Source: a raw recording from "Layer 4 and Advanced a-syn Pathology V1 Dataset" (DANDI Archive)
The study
Alpha-synuclein preformed fibrils, which seed Lewy-like aggregates, were injected into mouse primary visual cortex (V1), and neuronal calcium was imaged there in vivo months later: layer 4 at 3-6 months, and a separate mouse line at an advanced stage.

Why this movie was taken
It is one of many recordings collected to follow V1 activity after injection, and was not chosen for what it shows. Live Scnn1a-Cre:GCaMP8s mouse 1778, 5 months after injection; the file does not say whether it got fibrils or was a control. Two-photon imaging of GCaMP8s, targeted mainly to layer 4 excitatory neurons; it brightens when they fire and does not label aggregates. Left: fluorescence, fixed contrast. Right: same field, dF/F above each pixel's 30th percentile in this clip, black 0% to white +135%; fine speckle is noise, embossed edges are tissue motion. The run is labelled DG, read as drifting gratings; stimulus times are not stored. The clip is a 59.6 s excerpt (raw frames 400-999 of 1500, 10 Hz, 4 averaged per frame, so 0.4 s apart), rigidly aligned and smoothed. Scale not recorded; the picture may be rotated or mirrored.

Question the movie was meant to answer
Which labelled cells in this field change in brightness during the visual stimulation run, when, and are the changes shared or separate?

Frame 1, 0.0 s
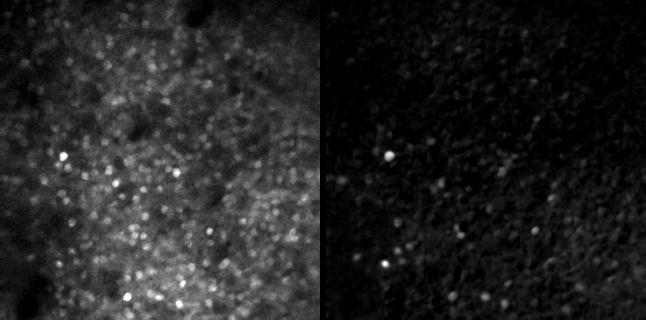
The field is a sheet of mouse primary visual cortex packed with small round GCaMP8s-labelled cell bodies, mostly layer 4 excitatory neurons by targeting, set in a haze of labelled processes and out-of-focus cells; the dark gaps are probably blood vessels or unlabelled tissue. Layer 4 is the main cortical target of visual thalamic input, and its neurons also excite one another under local inhibition. When a neuron fires, calcium enters through voltage-gated channels and GCaMP8s brightens, so each soma reports recent spiking. In healthy V1, drifting gratings drive cells according to orientation, direction and receptive-field position, so sparse, differing responses are expected. Alpha-synuclein aggregates could disturb this, but this animal's treatment is unknown and aggregates are not labelled.

At this moment activity is sparse. Two neurons on one flank of the field are far above their own baselines, about a dozen others are modestly raised, and most sit near baseline. Raw brightness is a poor guide: one of the two most active cells is unremarkable in raw fluorescence, whereas several of the brightest somata are only modestly elevated, probably reflecting higher resting calcium or more indicator. The neuropil shows no field-wide rise. Whether a grating is on cannot be told.

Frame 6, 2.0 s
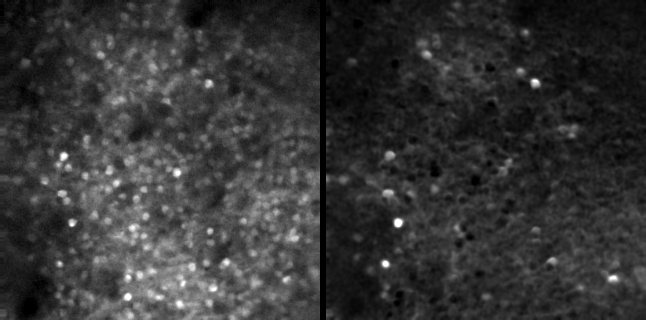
Activity passes from one set of neurons to another, with a weaker, more widely shared rise beneath it. Of the two cells most active at the start, one fades within about a second to a modest level while its flank neighbour stays high, so their spiking is not locked together. A neuron in the opposite upper part of the field switches on by 0.4 s, peaks around 0.8-1.2 s and is still raised. Another on the first flank climbs from 1.2 s to become one of the strongest. Several scattered cells join by 1.6-2.0 s. Such staggered onsets suggest differing inputs or tuning rather than one synchronous discharge.

By 2.0 s the neuropil has brightened across much of the field, leaving some somata as dark holes: those cells stayed near baseline while surrounding labelled processes gained calcium. A grating onset or an arousal change could recruit the network this way, though slight tissue movement may add to it.

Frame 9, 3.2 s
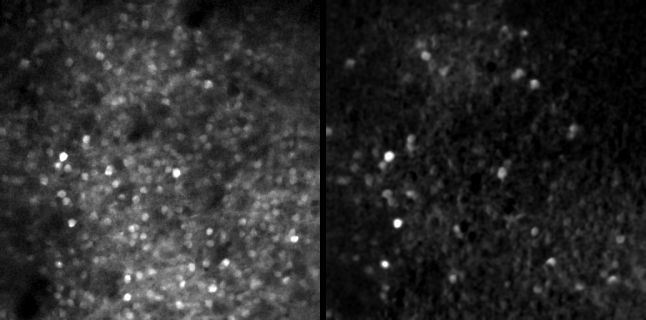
The shared rise subsides while individual neurons keep firing or join in, so the population and single-cell signals separate. The neuropil falls in steps and by 3.2 s is back to its modest level of 0.4-1.6 s, not to silence. Meanwhile the flank neuron that faded first jumps back to the top of the display range by 2.4 s and stays there. Fading and returning within about two seconds points to a new bout of spiking. A thin process, probably a calcium-filled dendrite, runs from it toward its upper neighbour at 2.8 s. A central neuron climbs more gradually through 2.8 s. The two flank cells below remain high throughout, probably through continued spiking, though slow calcium clearance may contribute. The strong neuron on the opposite upper side decays to a moderate level while its close neighbour, which joined by 2.0 s, holds steady, so nearby cells are again not locked together.

The tissue is softest at 2.4 s and crisp again by 2.8 s. Several weak cells that appear at 2.8 s may therefore have been blurred rather than silent just before.

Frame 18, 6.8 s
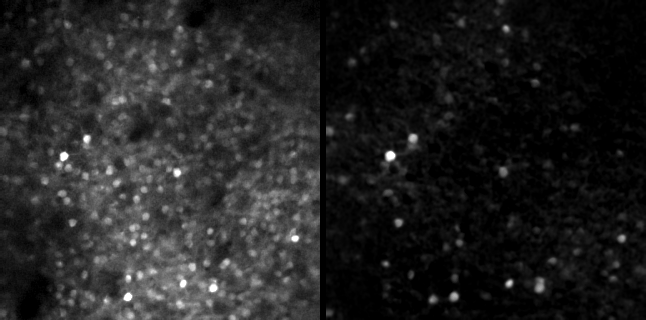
A second wave of activity recruits a mostly different set of neurons, chiefly in the lower part of the field. Two adjacent neurons on the flank opposite the early active cells are up by 3.6-4.0 s; by 5.6 s one is nearly gone and the other has halved. A lower-central neuron switches on by 4.4 s amid a local haze, probably active processes or out-of-focus cells, and another just above follows by 4.8 s. Several somata near the lower edge strengthen over the same period, and some outlast the shared rise.

The neuropil rises again from 4.0 s, mostly in the lower half, and is low by 5.6 s. It then surges across the whole field at 6.0 s, as high as before, and is gone by 6.8 s. The lower-edge neurons rebound with this surge and the tissue stays sharp, so shared input or arousal fits better than defocus.

The brightest early flank neuron dims by 5.6 s, then returns strongly at 6.4-6.8 s, probably a new bout of spiking about four seconds after the last, while the two flank cells below it mainly decay. Its upper neighbour also strengthens by 6.8 s, so nearby cells sometimes rise together, but reactivation remains selective.

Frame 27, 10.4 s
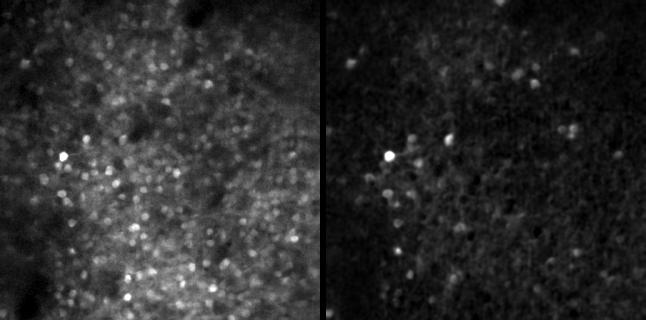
The second wave dies away, and by 10.4 s another broad rise recruits a different mix of neurons. The lower-edge cells fade from 7.2 s and are weak or near baseline by 9.2 s. The upper-field neuron that fired in the first seconds goes from weak at 7.2 s to strong at 8.0-8.8 s, then decays over about two seconds, as expected after a brief burst. A lower-flank cell peaks near 8.4 s, and the lower neuropil rises modestly at 8.0-8.8 s.

The brightest flank neuron declines to 9.2-9.6 s, then jumps back to the top of the range by 10.4 s. This repeat, about four seconds after its 6.4 s return, favours repeated firing over slow calcium clearance. The thin process running toward its upper neighbour is visible again, probably a calcium-filled dendrite. A neuron toward the centre switches on, and several upper-field cells rise as the neuropil brightens on both sides. Shared input or arousal could drive this. Slight tissue motion marks 9.6 s, but somata do not soften as the neuropil rises, so defocus is an unlikely cause.

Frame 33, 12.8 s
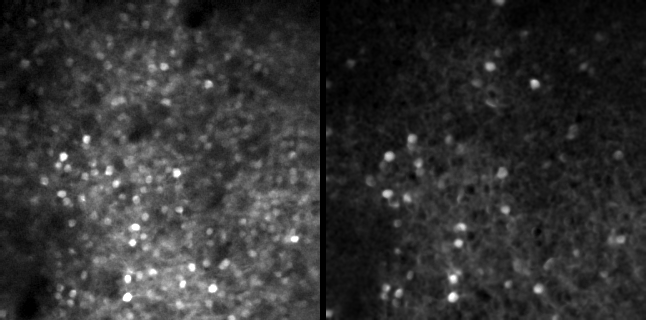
The shared rise of 10.4-10.8 s ends and another begins by 12.4 s, while some neurons follow their own schedule between them. The neuropil is low from 11.2 to 12.0 s, yet a lower-central neuron brightens steadily through this lull, as does one above it more weakly. Their signals therefore cannot simply be neuropil spilling into the somata; gradually accumulating spikes are likely.

On the active flank, the cell below the brightest neuron jumps to the top of the range by 10.8 s, then both dim by 12.8 s. The central neuron active at 10.4 s fades early, whereas an upper-field neuron that was only moderately raised strengthens at 12.0-12.4 s and remains strong.

At 12.4 s several lower-field cells switch on together as the neuropil rises, mainly in the central and lower field; others join at 12.8 s. Little embossing accompanies this and somata are at their sharpest, so shared synaptic drive, from a grating or arousal, is more plausible than motion or defocus.

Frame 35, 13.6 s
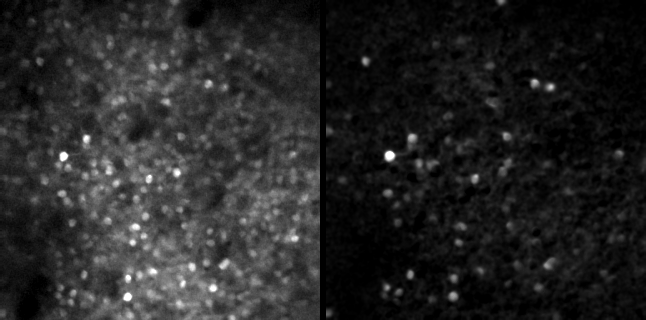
The shared rise ends abruptly between 13.2 and 13.6 s, while a small, different set of neurons fires through the decline. The neuropil is almost unchanged at 13.2 s and has halved by 13.6 s. The lower-central and lower-edge cells recruited with it fade from 13.2 s, as does the cell below the brightest flank neuron. That flank neuron instead climbs through 13.2 s to the top of the range, with the thin process beside it visible again, so another bout builds as population activity falls.

In the upper field, the persistently active neuron gains a close neighbour that is strong by 13.2-13.6 s, while another strong cell nearby fades. An isolated cell in the opposite upper field and two central cells also become prominent by 13.6 s. Separate inputs or tuning could explain these opposing changes. Somata are no crisper at 13.6 s than at 13.2 s, so a change of focus does not account for the swap, although slight embossing remains.

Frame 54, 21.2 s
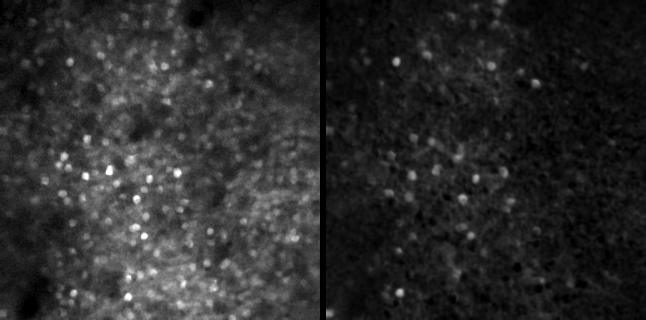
Two bursts of shared recruitment build into the broadest activity so far. At 14.0 s about a dozen neurons brighten sharply within one sample, including one central cell and the lower-flank group. These stay strong at 14.8 s although the neuropil has fallen. By 15.6-16.0 s several central neighbours and an adjacent lower-central pair have joined them, with diffuse neuropil signal around them. Common excitatory input, perhaps amplified by local recurrent connections, could produce this, and a grating is possible.

The neuropil, still raised at 16.8 s, vanishes by 17.2 s, yet these somata fade over several seconds. GCaMP8s usually clears faster than this after isolated spikes, so tapering firing is likely. The brightest flank neuron instead declines from 14.8 to 18.4 s, with only a brief partial return near 19.6 s.

By 19.6-20.0 s activity has moved to the upper field, where the persistent neuron rebrightens and a previously quiet cell switches on within one sample as the neuropil rises again. At 21.2 s modest central activity accompanies a further neuropil rise.

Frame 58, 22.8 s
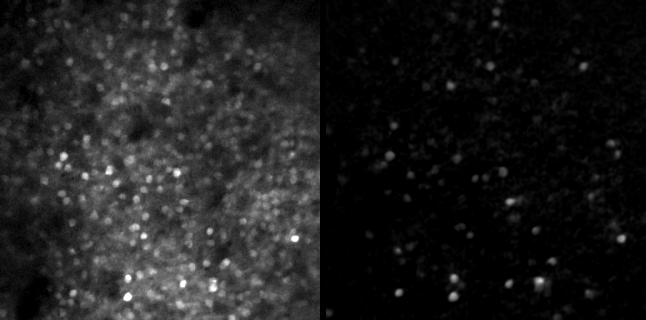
Activity shifts from the modestly active central group to the lower field as the shared neuropil rise ends. Two lower-field neurons lead, switching on by 21.6 s while the neuropil is still raised. A lower-central neuron follows, becoming strong by 22.0 s. By 22.4 s further lower-edge cells, and one near the side edge, have brightened sharply. Most remain well above baseline at 22.8 s, when the neuropil is nearly silent, so their signals are not simply neuropil contamination. Successive recruitment by differently tuned inputs is plausible, perhaps helped by local excitation.

The central cells dim at 22.0 s and mostly stay low once somata look crisper again, so their decline probably reflects reduced firing rather than defocus alone. Focus recovery may, however, exaggerate the abrupt onsets at 22.4 s. In the upper field, two strong neurons fade while two others rise, so turnover there is also cell-specific.

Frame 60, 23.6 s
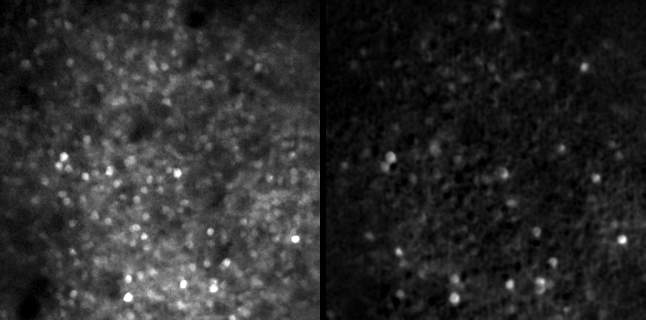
The lower-field ensemble persists through the quiet between shared rises while a few neurons strengthen on their own, and then another broad signal rise begins at 23.6 s. At 23.2 s the neuropil is still nearly silent, yet one neuron on a side flank has climbed and an upper-field cell near the opposite side strengthens. Their firing therefore probably reflects selective input rather than a population-wide event.

The lower-edge cells dim at 23.2 s, when the image is at its softest, and most brighten again at 23.6 s, so blur probably exaggerates the dip. The lower-central neuron and two upper-field cells do fade. By 23.6 s the flank neuron's adjacent partner has joined it, and the strong cell near the opposite side edge brightens further as another switches on above it.

The neuropil rises across the field within one sample, leaving soma-sized dark holes. Shared synaptic drive or arousal is possible, but slight streaking and dark rims beside active cells point to some tissue movement, so the holes do not show suppressed firing.

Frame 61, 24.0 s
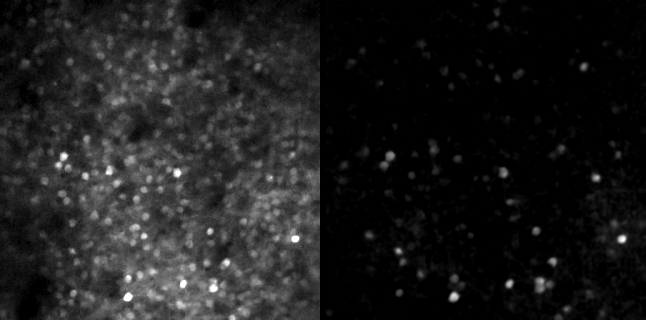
The broad rise at 23.6 s disappears within one sample, while almost the same neurons stay active, so the underlying firing pattern changes little. The neuropil is back at baseline by 24.0 s, the dark soma-sized holes and rims are gone, and active somata look round and crisp again. Its cause stays open. Slight movement fits the vanishing rims, but the tissue was blurrier at 23.2 s, when the neuropil was silent, so defocus alone does not produce such a rise. A brief shared event also fits, since GCaMP8s fluorescence can halve in about 0.2 s (measured in fly visual neurons, PMC10060165).

The neuron near the side edge remains the strongest, and several lower-edge cells, the central cell and the flank pair stay well above baseline. Their persistence through both the rise and the quiet neuropil supports real somatic calcium, from continued spiking or slow clearance. Many weakly raised cells in the upper and central field are now distinguishable, but they were probably masked at 23.6 s rather than newly recruited. Only the neuropil around the side-edge neuron keeps a faint local signal, possibly active processes.

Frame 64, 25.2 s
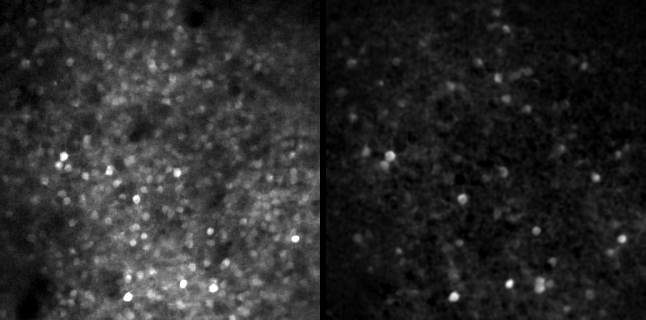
The network falls quieter for about a second, and then a new shared rise arrives at 25.2 s with selective firing on top of it. Through 24.8 s the weakly raised central and upper-field cells sink toward baseline while the neuropil stays silent. The strong side-edge neuron and the central cell dim gradually, as expected if firing tapers and calcium is cleared, while two lower-edge neurons and the flank pair hold up better.

By 25.2 s a neuron between the flank pair and the lower field jumps from near baseline to among the strongest, probably a fresh burst. The upper cell of the flank pair strengthens and several upper-field cells rise, yet the side-edge neuron and the central cell do not rebound, so recruitment is again selective. The neuropil brightens across most of the field in the same sample. Unlike at 23.6 s, active somata remain round and crisp, favouring shared drive from a grating or arousal, although dark soma-sized holes leave a small focus shift possible.

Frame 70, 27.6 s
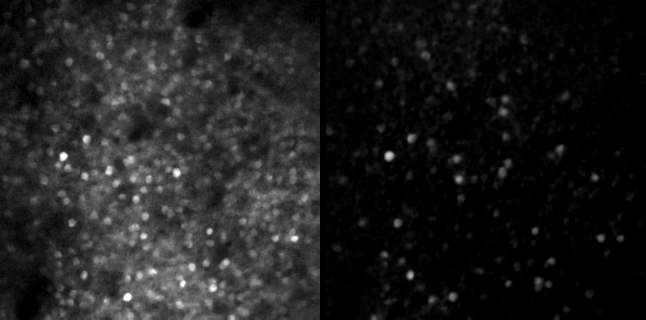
The shared rise builds to about 26.0 s and then subsides, while individual neurons peak at different times and a new group takes over on the opposite flank. Two neurons above the side-edge cell are strongest at 25.6-26.4 s, then decay over about a second. The side-edge neuron itself strengthens again from 25.6 s and peaks at 26.0-26.4 s. As it fades, its close neighbour, rising from 26.0 s, becomes comparably strong, suggesting offset inputs or different tuning. The cell below the flank pair declines early, consistent with a brief burst, and an upper-field neuron is prominent only at 25.6-26.4 s.

The brightest flank neuron stays high as its partner fades. By 26.8-27.6 s a lower-flank neuron, others near it and a cell above the pair switch on while most of the population falls. The neuropil vanishes abruptly by 27.6 s; slight streaking and softer somata at 27.2 s suggest motion prolonged or exaggerated its tail.

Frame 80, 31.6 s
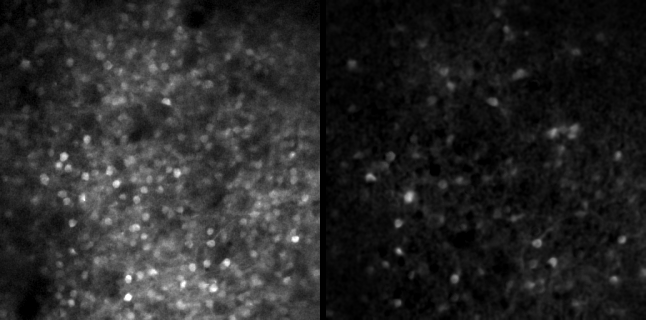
The ensemble active at 27.6 s winds down into the quietest moment of recent seconds, and then a largely different group takes over. The strongest flank neuron and most central and lower-field cells fade through 28.8 s and are weak by 29.6 s, as expected when firing stops and calcium clears. The streaked field-wide signal at 28.4 s is gone at 28.8 s, so it is probably tissue motion.

One upper-central neuron brightens by 29.6 s, during this lull, and persists, suggesting selective input ahead of the wider recruitment. Several flank neurons follow by 30.4-30.8 s. One just below them emerges from a diffuse local glow to become among the strongest by 31.6 s, when a compact cluster on the opposite side is also bright, perhaps through shared local input. A lower-field neuron now shows a thin attached process, probably a dendrite.

The neuropil also rises, but embossing at 30.4-30.8 s and dark holes at 31.6 s suggest that motion or a focus shift contributes, perhaps also exposing the process.

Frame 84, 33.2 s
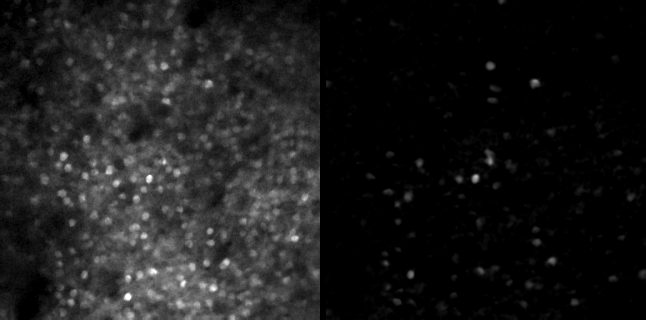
Activity passes from the flank neurons and the compact cluster to a small central group and two upper-field neurons, with the two sets overlapping. The cluster dims by 32.4 s, as one upper-field neuron switches on. By 32.8 s several central cells and a second upper-field neuron have risen, while the upper-central neuron that led the previous wave fades. The central onset occurs while some neuropil signal remains, so it does not depend on the final clearing. Staggered, differently tuned inputs with local excitation could explain this handover.

By 33.2 s one central neuron is the strongest, and a lower-flank cell has also brightened. The strong flank neuron, high through 32.8 s, drops abruptly, and the neuropil vanishes in the same sample. Somata do not sharpen as this happens, so an end to shared drive is at least as likely as a change of focus.

The lower-field neuron's thin process is still visible at 32.0 s and gone by 32.4 s, although its soma stays raised and a faint round neighbour appears beside it. Tissue motion at 32.0 s or the end of dendritic activity could explain this.

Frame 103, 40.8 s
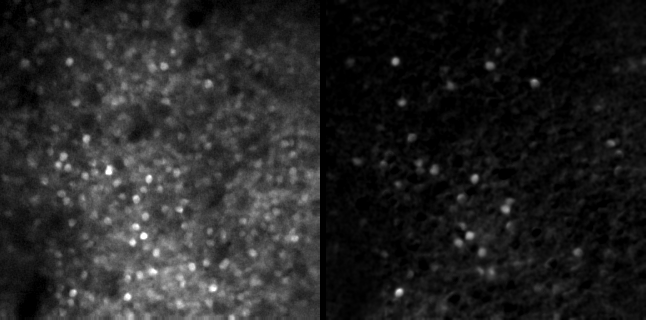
Activity stays sparse but turns over almost completely, and a lower-central ensemble then builds as the neuropil rises. One upper-field neuron and one lower-field neuron peak at 34.0-34.8 s, beginning while the neuropil is silent, so selective input or tuning is more likely than a shared event. By 35.6 s two neurons on the early active flank and a lower-central cell have joined. The central neuron stays raised throughout, dimmest near 40.0 s; this outlasts GCaMP8s clearance and implies continued firing.

A modest lower-field neuropil rise at 36.8 s is gone by 37.2 s. At 38.4 s a previously quiet upper-flank neuron is strong, and a cell below it follows at 38.8-39.2 s during a field-wide rise that vanishes by 39.6 s. Streaking and soft somata at 39.2 s mean motion contributes to that rise. Lower-central neurons are then added one after another through 40.8 s, possibly helped by local excitation. Both earlier upper-field neurons return, and a lower-edge cell brightens sharply.

The adjacent pair right of centre swaps: one member peaks at 39.2 s, the other from 40.4 s. Embossing at 40.8 s may exaggerate this and the weak field-wide rise.

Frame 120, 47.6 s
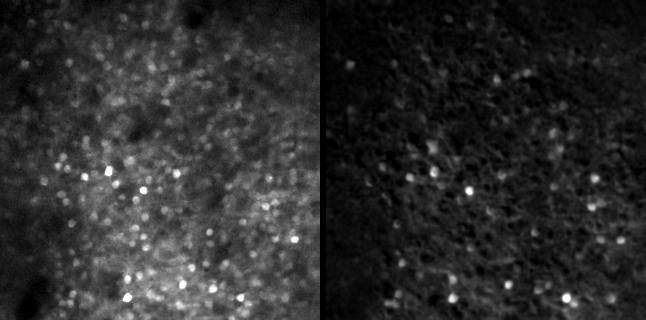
The lower-central ensemble peaks with a shared rise at 41.2 s and outlasts it, then gives way to a central and flank group and later to lower-edge and side-field neurons. Two lower neurons jump from weak to near the top of the range at 41.2 s, while somata are crisp, which favours real shared drive. At 42.0 s the neuropil is silent, yet several ensemble members remain active; most fade by 44.0-45.2 s.

By 43.2 s a central neuron and a neuron on the early active flank jump to the top of the range in one sample, as the neuropil rises again. The central one was near baseline at 42.0 s, when its close upper neighbour was active; that neighbour then dims, suggesting different inputs or tuning. Both newly active cells decline from 44.4 s, but only the central one rebounds fully, by 46.0 s, probably with a second burst.

Lower-edge neurons and a side-edge pair strengthen by 45.6-46.4 s with little neuropil signal, favouring selective recruitment. By 47.6 s another lower-edge neuron and two side-field cells are strong, while streaking and dark holes suggest that motion inflates the broader rise.

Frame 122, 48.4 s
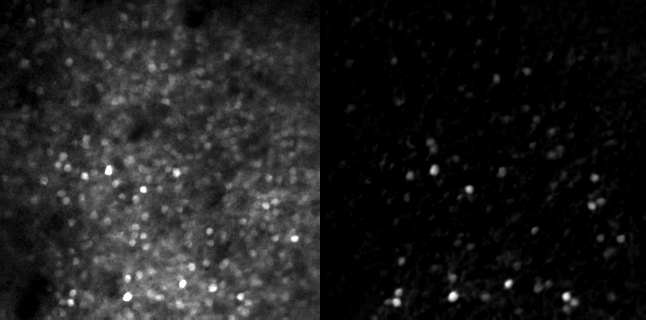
The broad rise drains away within about 0.8 s, leaving a sparse set of neurons still carrying calcium. The neuropil is weaker at 48.0 s, with less distortion around the somata, and silent by 48.4 s. Part of the 47.6 s signal was therefore probably motion, although some shared activity may also have been ending.

A close pair at the lower edge runs against this decline: both cells are moderate at 47.6 s, strongest at 48.0 s and still clearly raised at 48.4 s with the neuropil gone. That favours a fresh burst, perhaps from input the two share. On the opposite side, one neuron's neighbour brightens at 48.0 s, and both then dim. The central neuron steps down steadily, consistent with tapering firing and calcium clearance. The strongest lower-edge cell at 47.6 s dims only slightly, and two other lower-edge neurons and a flank neuron stay high, so the ensemble does not switch off as one unit.

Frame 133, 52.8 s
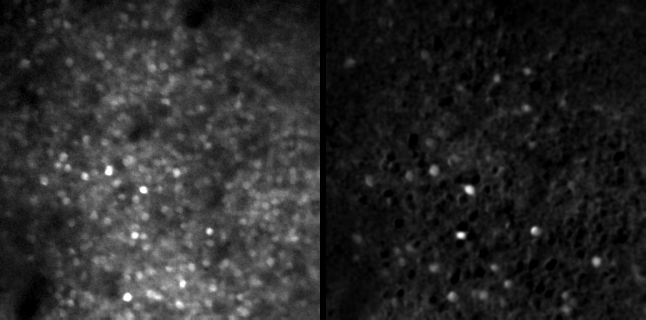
The lower-edge and side-field ensemble runs down into one of the quietest moments of the clip, and a small, spatially scattered group then takes over. The close lower-edge pair is nearly gone by 50.0 s, as expected after a brief burst. The strongest lower-edge neurons fade more gradually through 51.2 s, consistent with tapering firing and calcium clearance. The central neuron stays clearly raised even through the lull at 50.0-50.4 s, so it is probably still spiking.

By 51.2 s a lower-central neuron has switched on and one right of centre begins a climb that is strong by 52.0 s. Two upper-field neurons peak at 52.0 s, as does a lower side-field cell that was inconspicuous before. These onsets come with little neuropil signal, favouring separate inputs or tuning over one shared event.

At 52.8 s the upper-field pair weakens while the central and lower-central cells brighten further. Dark holes, rims and a larger alignment shift mean that tissue movement probably explains much of the field-wide rise and may exaggerate that last brightening.

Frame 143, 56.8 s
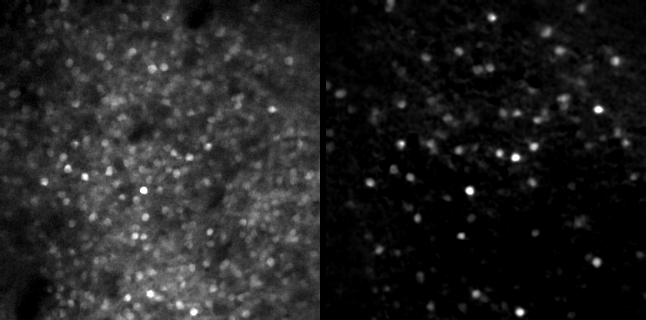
The small scattered group gives way to the broadest recruitment so far, concentrated in the upper and middle field, while the central neuron fires throughout. That neuron stays at the top of the range even when the neuropil is nearly silent at 56.8 s, so its earlier brightening was not mainly motion. The lower-central cell and the one right of centre instead fade through 54.8 s.

One upper-field neuron flares at 54.0-54.4 s and then weakens. At 54.4 s about a dozen neurons brighten sharply within one sample, including cells near the side edge, right of centre and at the lower edge, with a moderate neuropil rise. Others accumulate through 55.6 s, including a close neighbour of the right-of-centre cell, until about 45 are active. Shared input amplified by local excitation is plausible, perhaps from a grating, though dark holes and embossing at 55.6-56.0 s mean motion inflates the neuropil rise.

A beaded strand from one upper-field soma, possibly a dendrite, breaks into separate spots by 56.8 s. Another pair and a top-edge cell appear as the neuropil vanishes, so a small focus shift may contribute to both.

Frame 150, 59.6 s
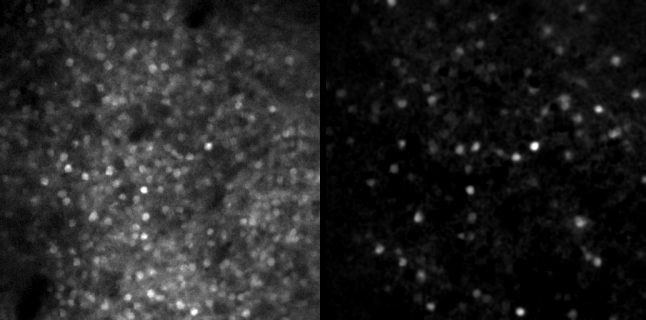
The broad recruitment thins over about two seconds and the neuropil falls silent by 58.8 s, although some two dozen neurons remain raised; a few then carry activity into the start of another rise. The central neuron holds through 58.0 s, then dims, as expected if its long firing bout tapers and calcium clears. The strong side-edge neuron and most upper-field cells also fade.

Right of centre, the strongest cell declines while a neighbour a few cell diameters away stays high through the quiet point, then climbs to become the strongest in the field by 59.2-59.6 s. This opposite change in nearby somata cannot come from shared neuropil or uniform motion, and points to differing inputs or tuning.

Lower-field cells on both sides brighten from 59.2 s, and another appears at the upper side edge. The neuropil rises weakly by 59.6 s with dark holes, so motion may contribute. The clip ends with selective turnover continuing; without stimulus times or treatment, neither gratings nor pathology can be assigned a role in these last changes.

